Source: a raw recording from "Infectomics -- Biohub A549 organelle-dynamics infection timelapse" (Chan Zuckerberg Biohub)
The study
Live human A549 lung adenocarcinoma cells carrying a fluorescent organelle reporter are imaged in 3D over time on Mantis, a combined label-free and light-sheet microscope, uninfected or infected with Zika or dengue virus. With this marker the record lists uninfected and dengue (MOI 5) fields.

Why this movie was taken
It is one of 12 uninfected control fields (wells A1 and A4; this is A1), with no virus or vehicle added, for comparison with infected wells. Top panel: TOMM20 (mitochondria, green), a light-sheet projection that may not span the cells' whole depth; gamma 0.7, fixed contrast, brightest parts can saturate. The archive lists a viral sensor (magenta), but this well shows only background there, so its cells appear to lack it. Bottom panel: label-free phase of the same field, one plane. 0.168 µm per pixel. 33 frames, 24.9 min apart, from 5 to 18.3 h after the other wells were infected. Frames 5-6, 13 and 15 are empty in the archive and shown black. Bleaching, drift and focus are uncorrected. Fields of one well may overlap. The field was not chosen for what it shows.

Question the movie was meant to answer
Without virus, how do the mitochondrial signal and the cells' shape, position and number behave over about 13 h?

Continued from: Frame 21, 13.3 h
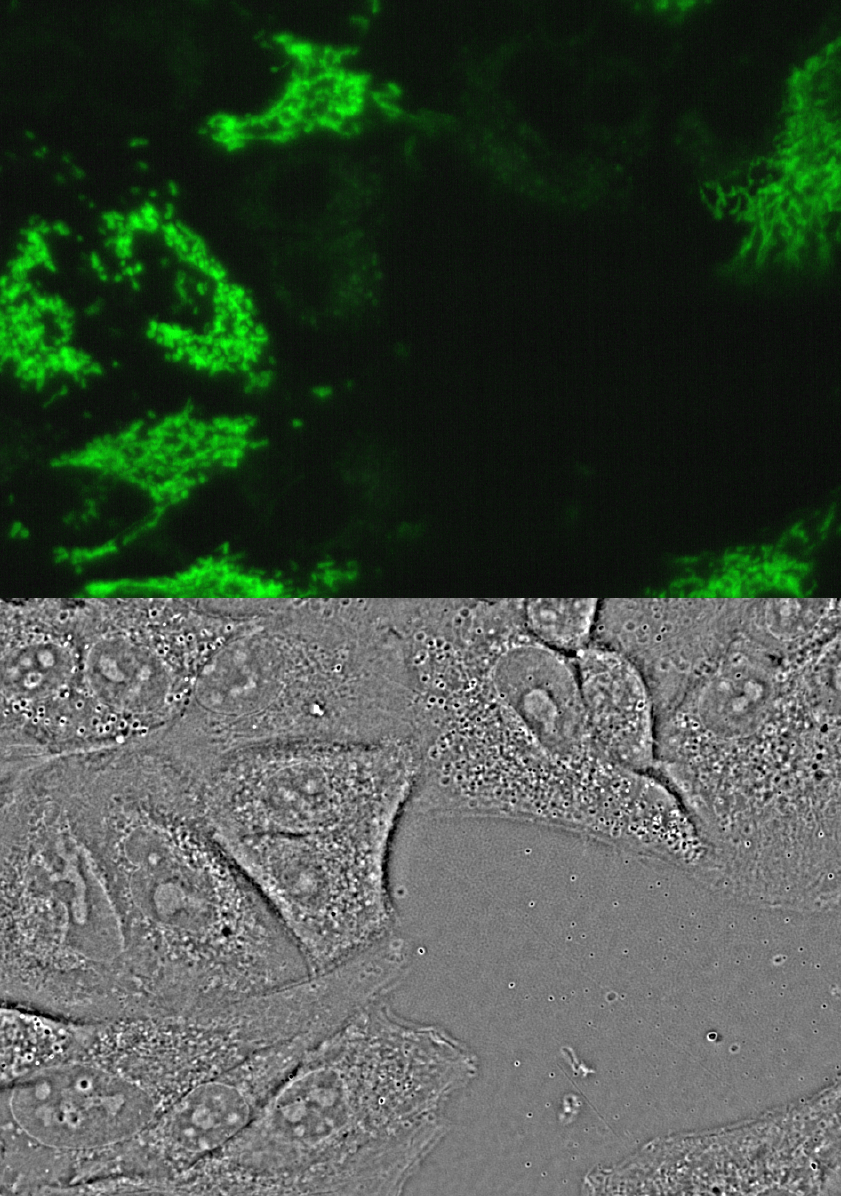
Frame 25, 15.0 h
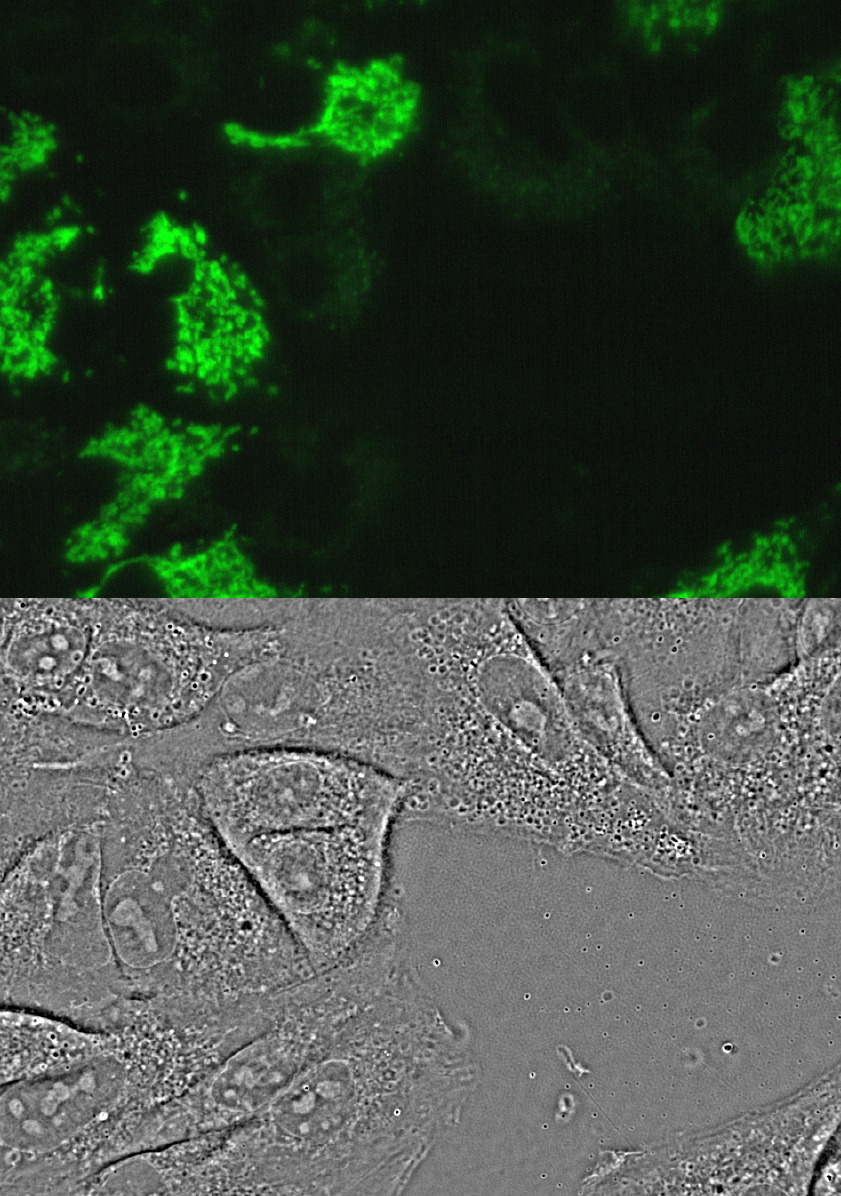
The cells mainly rearrange, with no new mitotic rounding visible. The crescent-bearing cell polarises: its nucleus shifts away from the wedge pair until it abuts the neighbouring cell. Its mitochondria, still ringing the nucleus at 13.7 h, gather step by step into a mass on the wedge-pair side plus a small cap. Microtubule motors and the pressing nucleus could both drive this.

The mitochondria there look like short rods or granules in successive frames. Fission could produce this, but so could tubules crowded or seen end-on in a thick mass. By 15.0 h the far cell's sinuous tubules have pulled back from its lamella and also look shorter. Fission, perhaps light-induced, is possible, but one frame cannot exclude a focus change.

The bright daughter packs its mitochondria into a round cluster toward the vesicle-packed cell, leaving a strand behind; its visible nucleus argues against mitosis. The fourth division's lower daughter has become a slender spindle, while the vesicle-packed cell beside it flattens. The cell that entered from outside the field brings its nucleus alongside that of the gap-edge cell. The wedge pair's outline bulges, so its edge tension has probably eased or its cells thickened.

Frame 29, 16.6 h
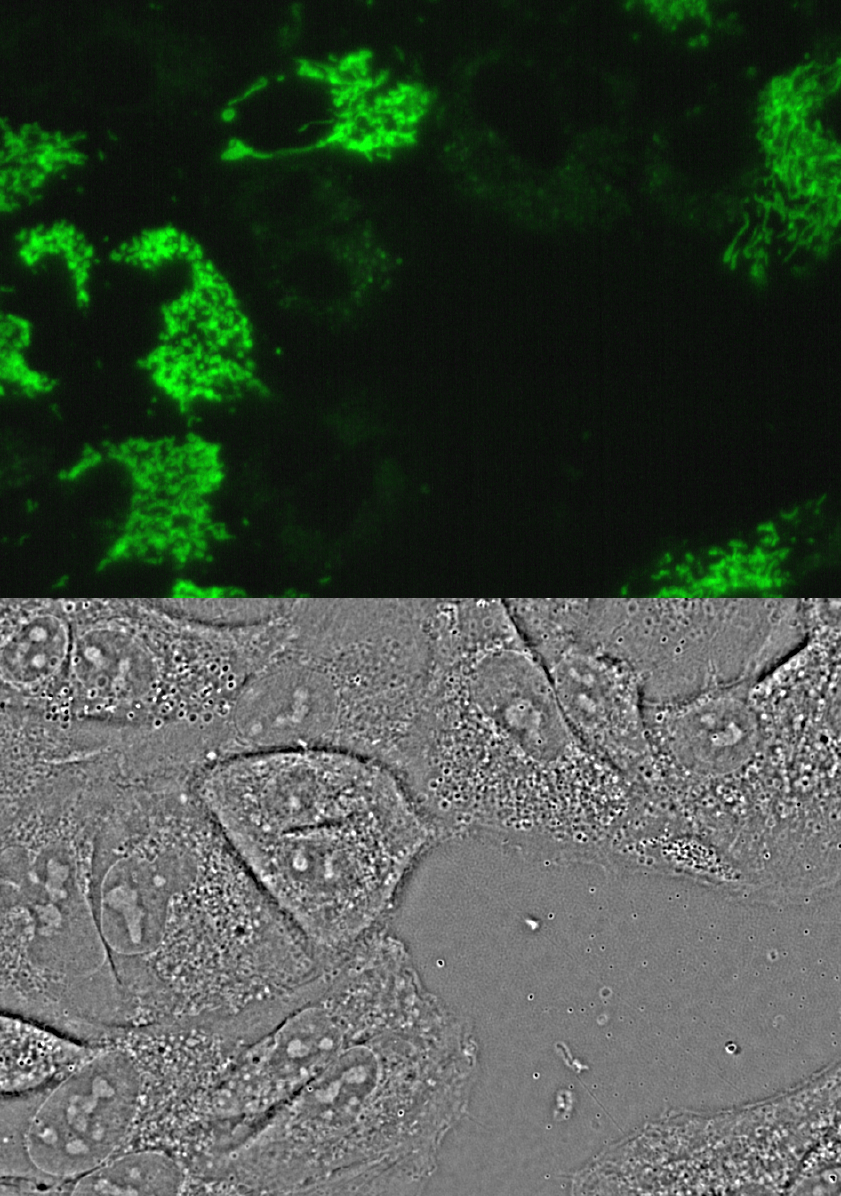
The sheet keeps remodelling without visible mitotic rounding, and its cells mostly flatten. The fourth division's slender daughter loses its steep edges from about 15.4 h and shows a broad nucleus with nucleoli, so its spindle shape was temporary. The wedge pair holds its outline until 16.2 h, then spreads a corner toward the gap by 16.6 h, probably by renewed protrusion and adhesion there. The far lower cell broadens its margin.

The far cell's tubules lengthen and reach back into its lamella by 16.2 h, so their shorter look at 15.0 h was not lasting fragmentation. Retraction, reversible fission or focus could explain it. The crescent-bearing cell still shows mostly short, granular profiles in the same frames, though crowding in its thick mass makes their true length uncertain.

The bright daughter's cluster stays on the vesicle-packed cell's side, while two thin mitochondrial arms now embrace its nucleus. The crescent-bearing cell's neighbour gradually separates its mitochondria into two groups around its nucleus, and the lowest cell gathers its band into a broad patch on the nucleus's gap side, probably through microtubule transport and nuclear displacement.

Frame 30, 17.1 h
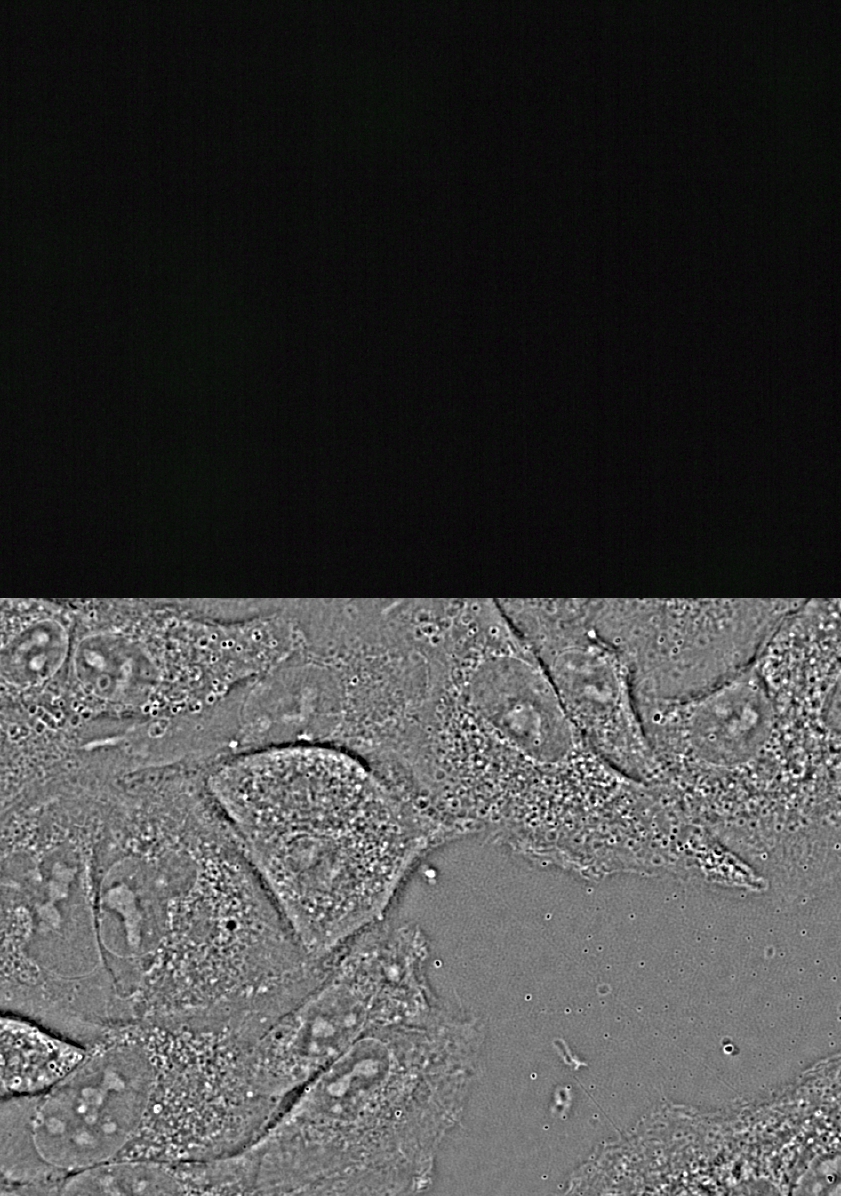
The two wedge cells are probably starting mitosis together. Their nucleoli, sharp at 16.6 h, have faded, and the upper nucleus and the boundary between the cells are obscured in a granular interior; only the lower nucleus keeps a faint outline. Neighbouring nuclei keep distinct nucleoli in the same plane, so a focus shift alone is unlikely. In chicken cells, nucleoli change visibly only in late prophase or prometaphase [PMC8823707]. No condensed chromosomes can be made out and both cells are still spread, so mitotic entry is likely but not certain; contraction that thickens the pair could also hide its nuclei.

The other cells remain intact and attached, with normal-looking nuclei, so the loss of TOMM20 signal in every bright cell at once is almost certainly an acquisition failure, not mitochondrial loss. Bleaching or mitophagy would be unlikely to erase all the networks within 25 min. Mitochondrial shape and position are therefore unknown at this time point.

The fourth division's slender daughter regains steep edges, so its flattening was also reversible. At the gap, the vesicle-filled lobe draws out into a point along the margin. The upper cell of the pair below the wedge pulls in part of its edge, while its lower partner keeps a broad lamella, so protrusion and retraction continue side by side.

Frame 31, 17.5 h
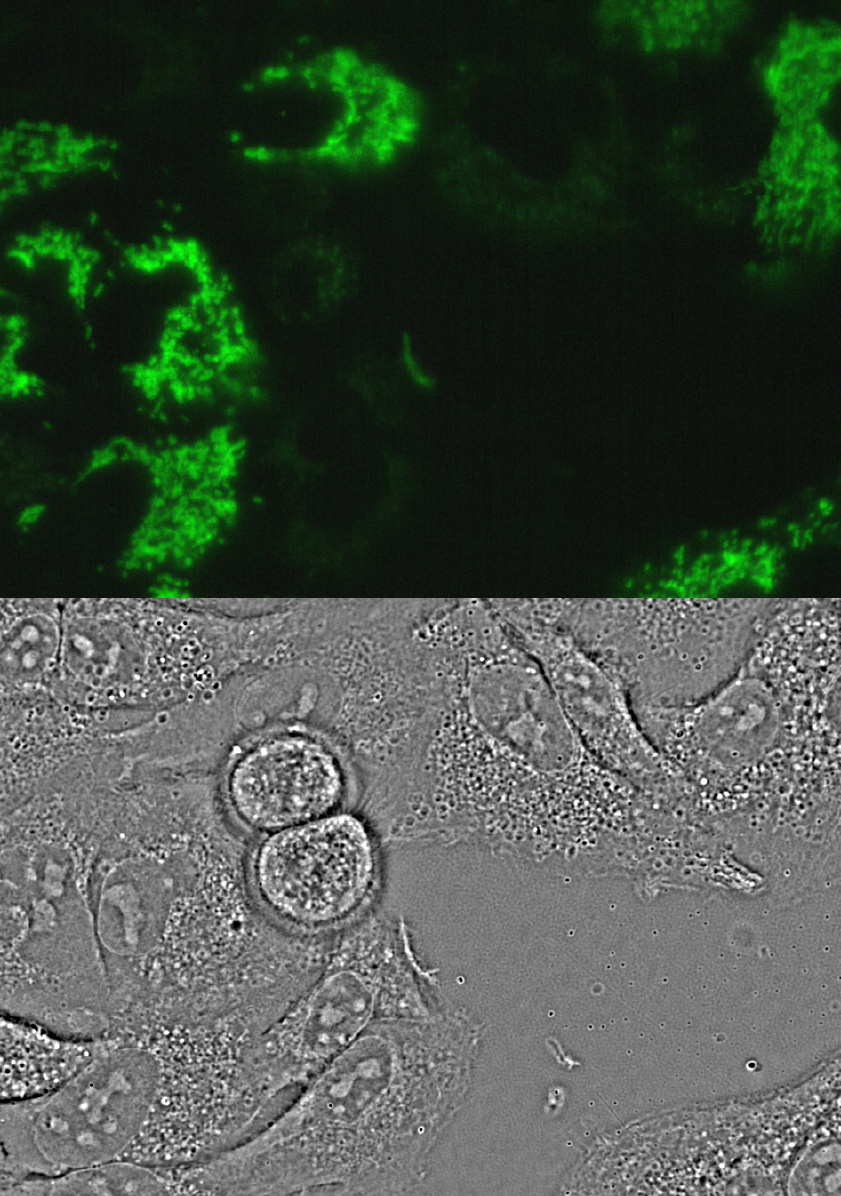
The wedge pair gives up its spread form and rounds almost completely within 25 min, as expected if both cells were entering mitosis at 17.1 h. Two similar refractile, granular spheres now press against each other where the pair lay. Both cells may have rounded into mitosis together, as sisters sometimes do. Alternatively, one cell divided and these are its daughters, but that would be fast given the nucleus still visible at 17.1 h, and would leave the other cell unaccounted for. Neither sphere shows a clear chromosome plate or furrow, and detachment under stress cannot be excluded. Faint TOMM20 encircles a dark centre in the lower sphere, so mitochondria probably surround its nucleus or chromosomes.

TOMM20 returns in all the bright cells, confirming the loss at 17.1 h was an acquisition failure. The crescent-bearing cell keeps its mitochondrial mass on the wedge side, and the earlier bright daughter still cradles its nucleus with mitochondrial arms. The fluorescent filament at the gap margin matches a refractile sliver, probably debris.

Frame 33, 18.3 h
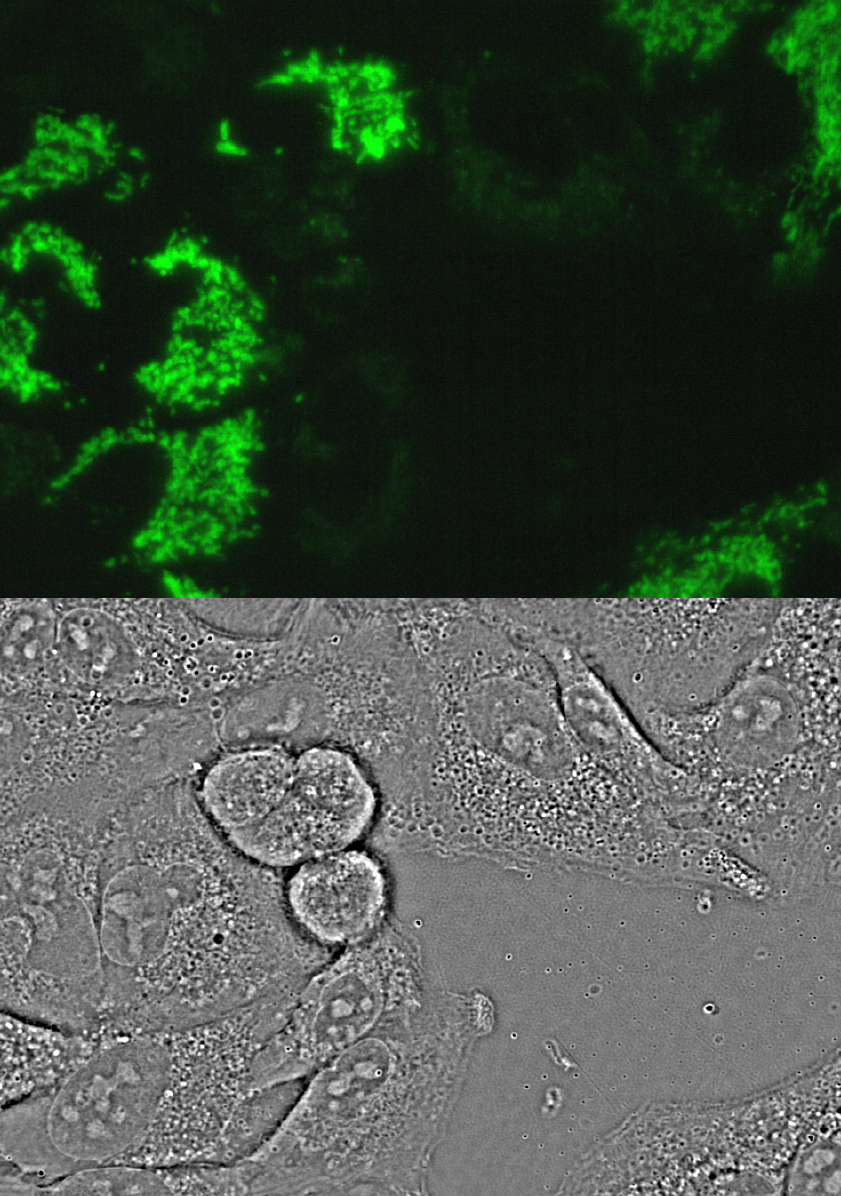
Both wedge cells divide almost together, settling the 17.5 h question: two cells had entered mitosis, and detachment under stress is now unlikely. By 17.9 h four smaller bodies stand in place of the two spheres. By 18.3 h the upper bodies are pressed into a tight cluster with less distinct boundaries, while the lowest stays round. Such synchrony would fit sister cells, though their origin was not recorded. Faint TOMM20 patches in both probable daughters of the lower sphere suggest that each inherited mitochondria.

The bright daughter loses one nuclear arm: its base disappears by 17.9 h, leaving an isolated fragment, through fission, retraction or a shift in depth. The crescent-bearing cell shows thin tubules at 17.9 h and beads again at 18.3 h, along with its neighbours. A change this quick and shared by several cells argues against lasting fragmentation in any one of them; focus probably contributes. The lower gap-edge cell gathers its lamella tip into a ruffle.

With six probable divisions, this uninfected field shows that rounding and mitochondrial rearrangement need no virus.

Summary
These uninfected A549 cells form a loose sheet that grows by division and reshapes through actin protrusion, contraction and adhesion. TOMM20 outlines mitochondria, which are probably repositioned by microtubule motors and the shifting nucleus.

Six divisions were probable: a gap-edge cell (by 6.2 h), a vesicle-rich cell (7.9-8.3 h, with a chromosome mass visible), a TOMM20-bright cell (by 10.4 h), a cell beside the vesicle-packed neighbour (12.5-12.9 h) and both wedge cells (nucleoli fading at 17.1 h, divided by 17.9-18.3 h). Several daughters spread within about an hour. The bright daughter's sparse mitochondrial signal became a dense network by 11.7 h, and the cell then migrated along the wedge pair, about 17 µm by 12.9 h.

Between divisions, cells narrowed and spread reversibly, and lamellae ruffled along the gap. With field drift of about 15 µm removed, the bare gap in view roughly halved, from about 3,900 to 1,850 µm². Surrounding margins advanced, one cell entered from the far side, and another moved in beside the gap-edge cell, travelling about 40 µm from 11.7 to 17.5 h. Mitochondria shifted between rings, fans, arms and one-sided patches. Some looked like short rods from 13.3 h, but traceable lengths in those crowded cells showed no clear lasting change, and focus varied. No clear cell death was seen.

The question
The movie answers it partly. TOMM20 remains strong in a minority of cells: the mean signal of bright mitochondria falls by only about a tenth over 13 h, uncorrected for bleaching, focus or limited projection depth. Their networks repeatedly rearrange (5.0, 8.7, 16.6 h). The split image at 12.9 h and the signal loss at 17.1 h are acquisition faults.

Shape and position are answered more clearly: cells stay attached except when rounding, and change outline within 25-50 min (12.9-13.3, 16.6-18.3 h). Divisions add cells, but entries and exits prevent a net count. A single field, with several empty frames, cannot define the control range. The dengue fields are needed to identify viral effects.

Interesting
1. The paired wedge cells lose sharp nucleoli at 17.1 h, round together at 17.5 h and divide by 18.3 h. They may be sisters with matched cell cycles, or chance neighbours. Near-synchrony is well supported, but kinship is a guess. In a leukaemia line, sisters' cycle durations were strongly correlated yet differed by about 2 h on average [PMC6303304], so agreement within 25 min would be close even for sisters. Longer lineage tracking with a FUCCI cell-cycle reporter would test it.

2. Mitochondria collect on one side of the nucleus, notably in the crescent-bearing cell as its nucleus shifts (13.7-15.0 h) and in the bright daughter, where most lie ahead of the nucleus as the cell migrates (11.7-12.5 h) and stay on that side later. The asymmetry is clear, but its cause is not: motors could move mitochondria, or the nucleus could displace them. Imaging nuclei, microtubules and the centrosome, then acutely perturbing kinesin, dynein or nucleus-cytoskeleton links, could separate these.

3. Refractile vesicles differ greatly between neighbours and pass to both daughters at 8.3-8.7 h. They may be lipid droplets or lamellar bodies, so their load could mark metabolic state or alveolar type II-like differentiation. The variation is certain, but vesicle identity is not. BODIPY and ABCA3 or LysoTracker labelling, combined with lineage tracking, would test identity and inheritance.

